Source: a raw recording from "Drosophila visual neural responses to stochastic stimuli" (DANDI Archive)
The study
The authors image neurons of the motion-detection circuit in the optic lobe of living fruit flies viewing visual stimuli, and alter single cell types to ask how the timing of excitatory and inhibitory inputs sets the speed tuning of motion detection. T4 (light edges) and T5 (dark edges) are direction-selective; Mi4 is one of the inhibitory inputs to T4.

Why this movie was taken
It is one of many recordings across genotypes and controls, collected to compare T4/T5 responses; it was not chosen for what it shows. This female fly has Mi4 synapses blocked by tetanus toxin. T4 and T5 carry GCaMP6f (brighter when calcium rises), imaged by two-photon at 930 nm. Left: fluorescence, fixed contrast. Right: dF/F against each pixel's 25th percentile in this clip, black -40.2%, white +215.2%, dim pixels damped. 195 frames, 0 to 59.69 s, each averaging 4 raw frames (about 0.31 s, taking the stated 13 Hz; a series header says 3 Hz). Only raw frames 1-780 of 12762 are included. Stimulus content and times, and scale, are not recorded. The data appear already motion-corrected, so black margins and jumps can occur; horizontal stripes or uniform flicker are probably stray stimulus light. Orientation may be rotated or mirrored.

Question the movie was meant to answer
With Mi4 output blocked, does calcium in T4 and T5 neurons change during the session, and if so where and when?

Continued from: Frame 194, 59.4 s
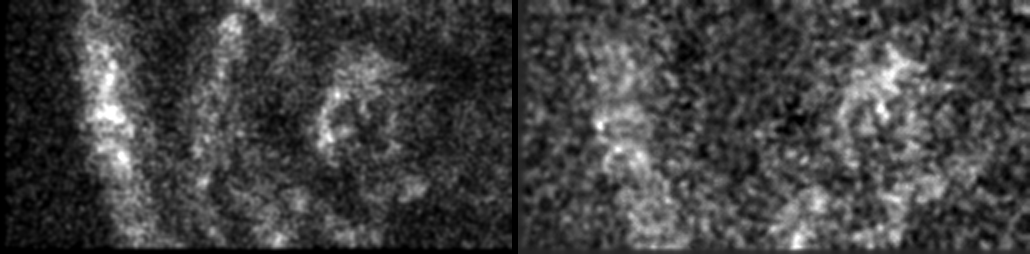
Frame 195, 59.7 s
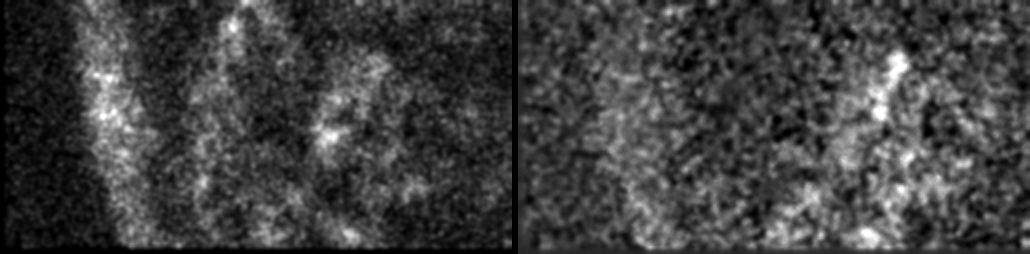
T4/T5 activity is still under way as the clip ends, but its balance has shifted. GCaMP6f in the uppermost first band is down to about 25-40% above baseline, while the middle and lower first band have declined only to about 55-85%. The far arc's broad rise narrows to a bright streak along its outer edge, although a slight tissue shift may sharpen that edge. At the lower border, the clumps below the second band fade slightly as a neighbouring patch farther from it brightens to more than double. A similar handover occurred near 11 s, so a similar sequence of local excitation, probably visual, may be recurring.

The clip ends mid-episode, so this response's full decay is not seen. Over the minute, with Mi4 output blocked, T4/T5 calcium does change: three broad episodes begin near 9, 35 and 58 s, each as the background light rises, mainly in the first band, far arc and lower-border neuropil. The second band responds briefly at 0.6 s and 22-23 s, and in the broad episodes, and one small arbor flashes at 51 s. Without the stimulus log or a matched control, these cannot show how Mi4 loss alters speed tuning.

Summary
T4 and T5 neurons detect local motion by combining excitation with delayed or offset inputs, and send direction-selective signals to the lobula plate. Mi4 normally inhibits T4; here tetanus toxin blocks its release, leaving other inhibitory inputs such as C3 and CT1 (PMC6338461). GCaMP6f reports calcium in two curved bands of neurites and a fainter far arc, whose layers I cannot identify.

The array was mostly quiet, interrupted by three broad episodes. From 8.9 to about 13 s (15 s in the far arc's cluster), calcium rose in the first band's upper half, then its lower end, the far arc and the lower-border neuropil. The second, from 35.1 to about 39 s, was about as strong in most of the first band and recruited similar regions in a different order. The third began by 58.5 s, strongest in the first band, and was still in progress when the clip ended at 59.7 s. The second band responded more weakly and briefly, in the episodes and alone at 22-23 s, and probably at 0.6 s. A small arbor flashed at 50.8-51.1 s. Most signals lasted one to two seconds at half height, up to nearly four in the cluster, with no visible rebound.

The background outside the tissue rises at about 8-13, 33.5-38 and from 57.5 s, and falls at about 20-26 and 45-50 s. This is probably stray screen light. Every broad episode falls on a rise; the cells are mostly silent during steady light or dimness.

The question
Yes: T4/T5 calcium changes during this minute with Mi4 output blocked. It rises mainly in the first band, far arc and lower-border neuropil, at 8.9-13, 35.1-39 and 58.5-59.7 s; in the second band at 9.8, 22.2-23.1, 36.3-36.9 and 58.8 s, and probably 0.6 s; and in one arbor at 51 s. Frames at 9.2, 10.2, 23.1, 36.3, 51.1, 58.5 and 59.7 s show this best; those at 20.0 and 47.4 s show the quiet state.

The movie answers where and when clearly for strong changes. Weak responses may be lost in noise, the third episode is cut off, and T4 cannot be separated from T5 with certainty. A toxin-control fly (rec_15983189) shows nearly the same background-light time course and broad activity at the same times, so the episodes themselves are not a product of Mi4 loss. Its imaging plane is not matched, so any effect on response size or speed tuning cannot be judged.

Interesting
1. The broad responses follow rising light, while the second band has one response of its own as light falls. T4 prefers moving light edges and T5 dark ones (PMC7069908), so the first band may be mainly T4 and the second richer in T5. I am confident of the timing, unsure of the identities: the second band also joins the broad episodes and misses the second darkening. In the control fly, too, some arbors respond with rising light and others at different times. Layer markers with light and dark edges shown separately would test it.

2. Arbors are recruited in turn. The first and third episodes share an order, down the first band with a late handover along the lower border; the second starts lower and ends higher. This may be a light edge crossing the column map in different directions. I am fairly sure of the order, less of the cause. Aligning frames to stimulus logs would test it.

3. One small arbor activates alone at 50.8-51.1 s, just after the light has finished falling. It could be spontaneous firing, possibly favoured by lost inhibition, or a response to a local dark feature. I am fairly sure it is calcium, unsure of its origin. Recording in darkness, with active and inactive toxin and sparse labelling, would separate these.

